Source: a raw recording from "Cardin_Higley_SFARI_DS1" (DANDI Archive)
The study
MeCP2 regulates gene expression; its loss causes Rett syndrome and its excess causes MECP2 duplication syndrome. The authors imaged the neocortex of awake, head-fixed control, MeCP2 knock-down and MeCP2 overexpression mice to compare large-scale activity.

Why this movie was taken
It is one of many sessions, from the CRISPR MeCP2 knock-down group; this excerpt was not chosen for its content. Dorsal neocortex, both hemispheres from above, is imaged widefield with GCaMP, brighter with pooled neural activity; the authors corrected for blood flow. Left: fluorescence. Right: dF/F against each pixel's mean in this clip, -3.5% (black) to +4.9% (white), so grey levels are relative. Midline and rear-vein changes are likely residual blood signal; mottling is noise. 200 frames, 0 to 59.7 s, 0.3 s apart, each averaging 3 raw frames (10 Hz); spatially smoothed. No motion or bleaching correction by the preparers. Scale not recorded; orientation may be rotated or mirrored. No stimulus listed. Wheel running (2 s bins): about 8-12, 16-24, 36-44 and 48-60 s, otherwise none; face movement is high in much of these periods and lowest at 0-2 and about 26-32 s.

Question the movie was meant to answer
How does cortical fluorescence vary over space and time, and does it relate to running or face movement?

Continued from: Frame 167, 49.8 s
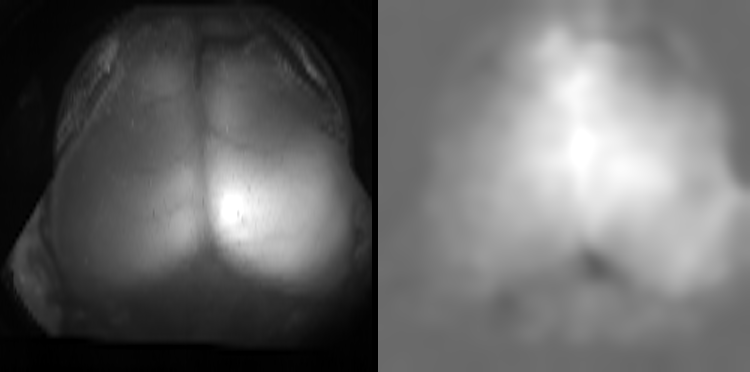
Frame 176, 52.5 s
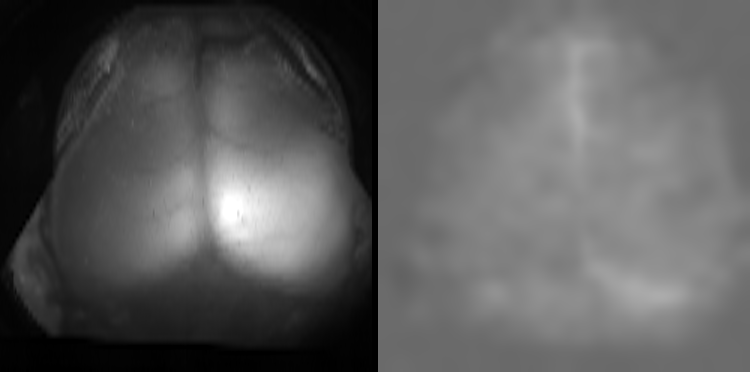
The cortical activation at running onset gives way to a violent venous swing, then settles at an intermediate level while running continues. The rear venous junction goes from near its mean at 50.1 s to a strong flare at 50.4 s, comparable with those of earlier bouts, spreading along the posterior sinus and lifting tissue behind the veins. Emptying of the veins explains this better than firing. Cortex had already begun to fall, and the flare trails the cortical rise by about 0.9 s; in all four bouts the rear veins brighten 0.6-1.8 s after the cortex, so the venous change follows rather than drives the cortical onset.

The junction drains over about a second, to 51.3 s, while central cortex loses half its excess by 50.7 s. Posterior-lateral cortex of the brighter hemisphere, probably visual, peaks at 50.4 s and stays raised slightly longer, recalling the backward shift at 9.3 s; late visual activity is possible, but the nearby flare makes it uncertain.

From 51.0 s both hemispheres sit about 1-2% above their mean, roughly a third of the onset peak but some 3% above the resting level, with no lasting patch. The wheel still averages 17-25 cm/s, so here the onset peak does fade despite fast running, leaving a smaller sustained component. The sinus, a side branch and one rear branch stay faintly bright, suggesting that the vessels remain slightly emptied.

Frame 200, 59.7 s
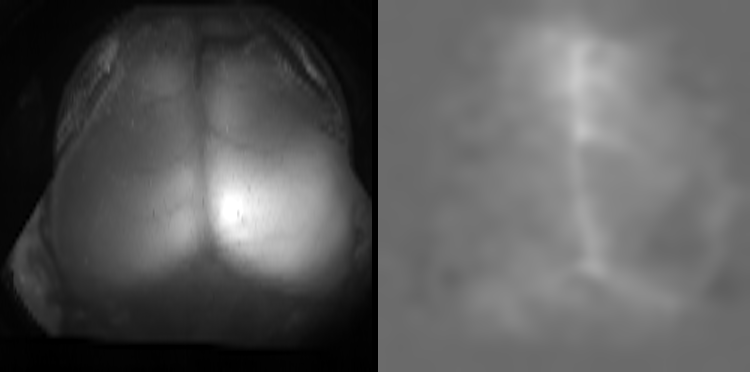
The cortex stays above its resting level as running continues, and a new rise joins a venous swing at the front of the brain. The rear junction darkens by 53.7 s. At 54.3 s the anterior sinus brightens abruptly, and within the same 0.3 s frontal and central cortex of both hemispheres rise by more than 1%; tissue behind the rear veins barely changes. A renewed burst of activity during fast running is plausible, but the anterior vessel makes the frontal part uncertain.

The anterior sinus and its side branch then stay strongly bright until about 57.6 s, while the rear junction lags near its mean until 55.8 s and brightens only briefly, most at 57.0 s. Local emptying of the anterior sinus probably explains this, and front and rear evidently need not flare together. Frontal cortex beside the midline, probably secondary motor, stays raised throughout.

The rear junction falls well below its mean at 58.2 s, posterior cortex of the brighter hemisphere dips with it, and both mostly recover by 59.7 s. Cortex sits only 0-1% above its mean as the wheel slows to an average of 8 cm/s.

Across the clip, a broad peak recurs near running onsets, and a smaller rise lasts through each bout while the mouse keeps running. Without controls, its relation to MeCP2 knock-down remains open.

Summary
In this awake mouse's dorsal cortex, firing neurons admit calcium and brighten GCaMP, while blood volume changes the same signal. Both hemispheres began low (0.0 s), with the mouse still. Broad activation appeared near all four running onsets: from about 8.1, 17.4, 35.7 and 49.2 s. It was usually strongest in central cortex of one hemisphere, probably somatosensory or sensorimotor, and included frontal or posterior-lateral cortex in some bouts. In other mice, neuromodulatory axons become active just before walking (PMC10238096). Each onset peak faded within about 1-3 s to a smaller rise that lasted while the mouse ran.

The rear venous junction flared 0.6-1.8 s after each cortical onset (peaks near 9.3, 18.9, 38.1 and 50.4 s), again at 11.1-11.4 and 41.4-43.2 s, and the anterior sinus at 54.3-57.6 s. Venous emptying explains these better than firing; no sideways brain shift was measurable. Cortex dipped after the first three bouts (12.3, 26.4-27.3 and 45.3 s). Recovery took about 6 s after the second, partly in abrupt steps, and was quick but incomplete after the third. At rest, medial posterior cortex on both sides twice brightened briefly (33.3-33.9 and 46.2-46.8 s). The clip ended slightly above the mean, with the sinus moderately bright (59.7 s).

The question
The movie answers in good part. Cortical fluorescence varies mainly as broad, bilateral rises and falls, with weaker regional patterns on top, and it relates strongly to running. Central cortex averages about +1.4% in running bins and -1.6% at rest, and follows wheel speed (rank correlation 0.94 over 30 bins, 0.92 within the 16 running bins). Levels near the clip mean during a bout (39.6-40.8 s) are still above rest. In the first three bouts fading parallels slowing; only the fourth shows the peak falling to about a third (51.0-53.7 s) at 17-25 cm/s. Face movement correlates too (0.85), but little remains once running is accounted for (0.17), whereas running keeps 0.75 with face held constant. Few, autocorrelated bins limit that comparison. Cortex also rises without running at 3.0 and 28.5-33.3 s. The sinus follows wheel speed equally well, and widefield GFP also responds at running onset in other mice (PMC12119086), so the neural share remains unresolved. One clip cannot show an effect of MeCP2 knock-down.

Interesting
1. Each bout has an onset peak and a smaller sustained rise. In other mice, noradrenergic axons respond mainly at movement onset while cholinergic axons stay active (PMC10238096), which could produce both parts. I am confident of the pattern, less of its neural origin. In two control clips from this dataset, central cortex stayed about 3-5% up during most of a 4-8 s run, but the veins were bright too, so comparing groups from this is only a guess. Aligning many haemodynamically corrected bouts to fine wheel and pupil traces, in control and knock-down mice, would test it.

2. The rear veins brighten after the cortex in every bout, and front and rear can change independently (43.2 and 56.1 s). Large draining veins lose haemoglobin early in locomotion (PMC11931294) and most dural vessels constrict (PMC4181491) in other mice, so emptying is likely. Similar flares occur in a control clip from the dataset, so they are not specific to knock-down. A calcium-independent excitation channel or reflectance imaging would settle the source.

3. The bilateral medial posterior events at rest (33.3-33.9 and 46.2-46.8 s), perhaps retrosplenial, rise while the venous junction and anterior sinus stay low. Local spontaneous activity is my preferred reading, with low to moderate confidence because the sinus crosses the patch. Atlas registration, more rest periods and simultaneous electrical recording would test it.

